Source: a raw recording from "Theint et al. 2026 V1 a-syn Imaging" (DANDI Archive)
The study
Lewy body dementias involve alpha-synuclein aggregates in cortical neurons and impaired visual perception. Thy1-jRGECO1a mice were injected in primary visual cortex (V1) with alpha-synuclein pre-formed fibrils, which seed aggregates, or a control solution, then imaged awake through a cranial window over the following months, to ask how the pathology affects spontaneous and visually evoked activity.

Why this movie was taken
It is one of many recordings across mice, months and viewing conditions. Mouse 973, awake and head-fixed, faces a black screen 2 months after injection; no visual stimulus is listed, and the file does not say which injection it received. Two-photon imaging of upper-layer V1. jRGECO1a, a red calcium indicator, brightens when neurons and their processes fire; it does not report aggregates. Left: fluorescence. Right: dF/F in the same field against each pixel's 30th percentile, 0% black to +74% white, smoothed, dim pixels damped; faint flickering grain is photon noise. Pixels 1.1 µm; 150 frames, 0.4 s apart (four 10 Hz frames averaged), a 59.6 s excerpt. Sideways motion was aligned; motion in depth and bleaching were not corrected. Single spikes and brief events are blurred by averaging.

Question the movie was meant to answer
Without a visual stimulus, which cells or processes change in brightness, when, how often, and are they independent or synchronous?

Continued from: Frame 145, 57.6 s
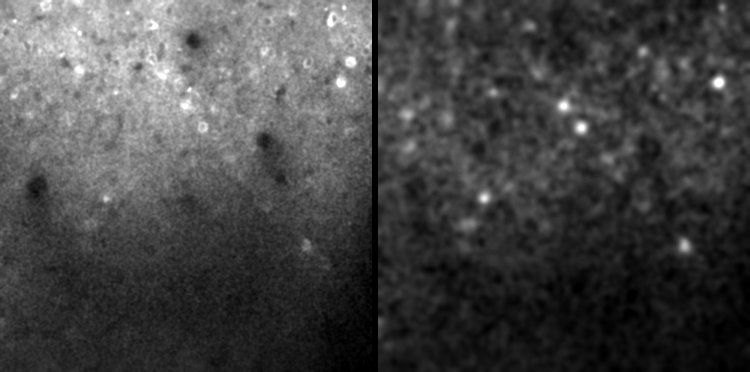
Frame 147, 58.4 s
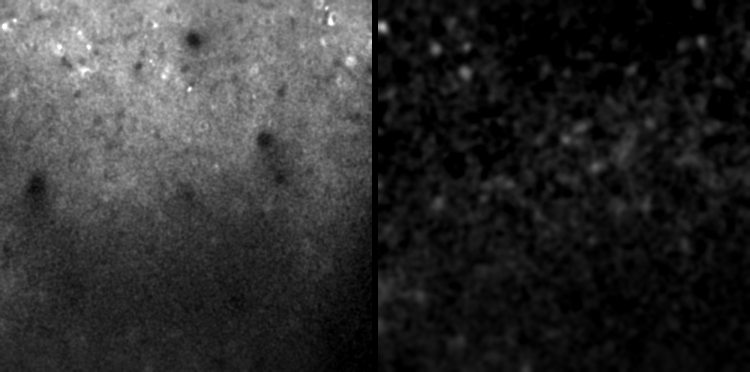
The five strongly active pyramidal cells or processes of 57.6 s lose signal as the burst of network activity ends. By 58.0 s they have dropped by about a third to four fifths, and by 58.4 s four are near baseline; neuropil falls over the same frames from about 18% to 11% and 4%. The edge-side body, the bordering structure and the dimmer-tissue cell all decline stepwise, roughly by half per 0.4 s, which is the pace of calcium clearance. The two neighbours fade similarly; the one that had only just brightened keeps about two thirds at 58.0 s, so nothing here is too fast for clearance, and my suggestion of sequential local input still stands.

The plane is still the usual one at 58.0 s, when most of the fall has happened. At 58.4 s a branched bright structure and other bodies appear near the far edge while the resting-bright cells dim slightly, so a small depth shift may be starting then. The sharp ring cell keeps a faint outline with little dF/F. The common ending therefore mostly reflects many cells falling quiet within about half a second, after staggered onsets.

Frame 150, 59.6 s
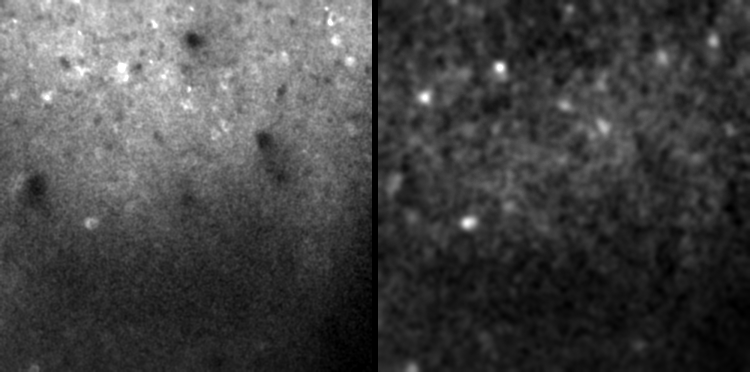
The tissue moves in depth at 58.8 and 59.2 s, and several pyramidal cells brighten as it comes back at 59.6 s. At 58.8 s the resting-bright edge cells shrink to fragments and an unusually large share of the unlabelled holes change contrast, so signals in these two frames cannot be compared with earlier ones. The thin, elongated signals near the far edge at 59.2 s are probably dendrites or axons of a neighbouring depth. At 59.6 s the edge cells regain part of their outlines, and three widely separated bodies show strong dF/F with neuropil near 17%. One is the ring bordering the dimmer tissue that fired at 38.8 s. Shared input could recruit them, but the returning plane may have helped to reveal them, so the timing of their onset is uncertain.

Over the whole excerpt, sparse, staggered firing predominates, as brief transients that build or fade over one to a few frames and recur as the same outlines in the same places. Grouped rises of cells with neuropil, strongest around 56.8 s, add a looser shared component. Depth motion can account for these last frames but not for the earlier rises.

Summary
Upper-layer V1 pyramidal neurons fire through recurrent circuits even without a stimulus. Each burst lets calcium in, brightening jRGECO1a within tens of milliseconds; clearance and indicator decay then dim it. In this excerpt activity was usually sparse, about two of 66 active sites at once, and most events lasted one to three frames. A peak typically kept somewhat under half its height after 0.4 s and under a fifth after 0.8 s, which fits half-decay times of 110 to 180 ms in lightly anaesthetised Thy1-jRGECO1a mice and 390 ms with viral expression [PMC6181368]. Sparse firing was interrupted by grouped rises of cells with neuropil at 12.8, 20.4, 23.2, 27.6, 30.8, 38.8 and 48.8 s, and a sustained one from 55.2 to 57.6 s that peaked at 56.8 s with neuropil near 33%. Vessels, unlabelled holes and resting-bright cells kept their shapes through these, so depth motion is not the main cause. It is clear only at 58.8 to 59.2 s. None of this shows an effect of alpha-synuclein.

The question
Largely answered. Scattered cell bodies, probable dendrites or axons, and diffuse neuropil all change in brightness. Many cells recur at the same place and shape: one ring cell around 5, 12, 23, 27, 44, 49 and 54 s, and a cell beside an edge cell mainly at 14, 25 and 55.6 to 57.6 s. Active sites gave mostly one to five visible events per minute, a minimum because small or brief events are blurred. Firing is neither fully independent nor locked. Most pairs of sites are nearly uncorrelated, yet more cells coincide than when each trace is shifted in time independently, even after the field-wide brightness is removed. So the pattern is staggered firing with loose, shared rises; whether arousal or movement drives them was not recorded.

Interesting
First, three neighbouring sites flared together at 23.2 and again at 55.2 s, which chance timing would rarely give, and all also fired apart. They may be a small ensemble with shared input. Confidence is moderate, from only two events; the full recording, or faster imaging, could test whether it repeats.

Second, two cells near the far edge have high resting fluorescence with little dF/F, apart from a modest rise of one around 56.8 s. They may express more indicator, carry indicator accumulated in lysosomes, which is known for these mice [PMC6181368], hold raised calcium that the percentile baseline hides, or be unhealthy. I am confident of the brightness, not its cause. Lifetime imaging with a suitable calcium sensor, then histology for indicator, lysosomes, cell health and aggregates, could test this.

Third, brightness sometimes falls across the field, deepest at 40.4 s, about 17% under its typical level. Neuropil activity in V1 can be coherent across the cortical surface [PMC5519560], so a lull is plausible, but blood absorbs light and alters two-photon signals [PMC12119086]. Steady bright spots did not settle it. Confidence is low. Recording pupil, running, vessel diameter and a calcium-insensitive fluorophore together would separate these.

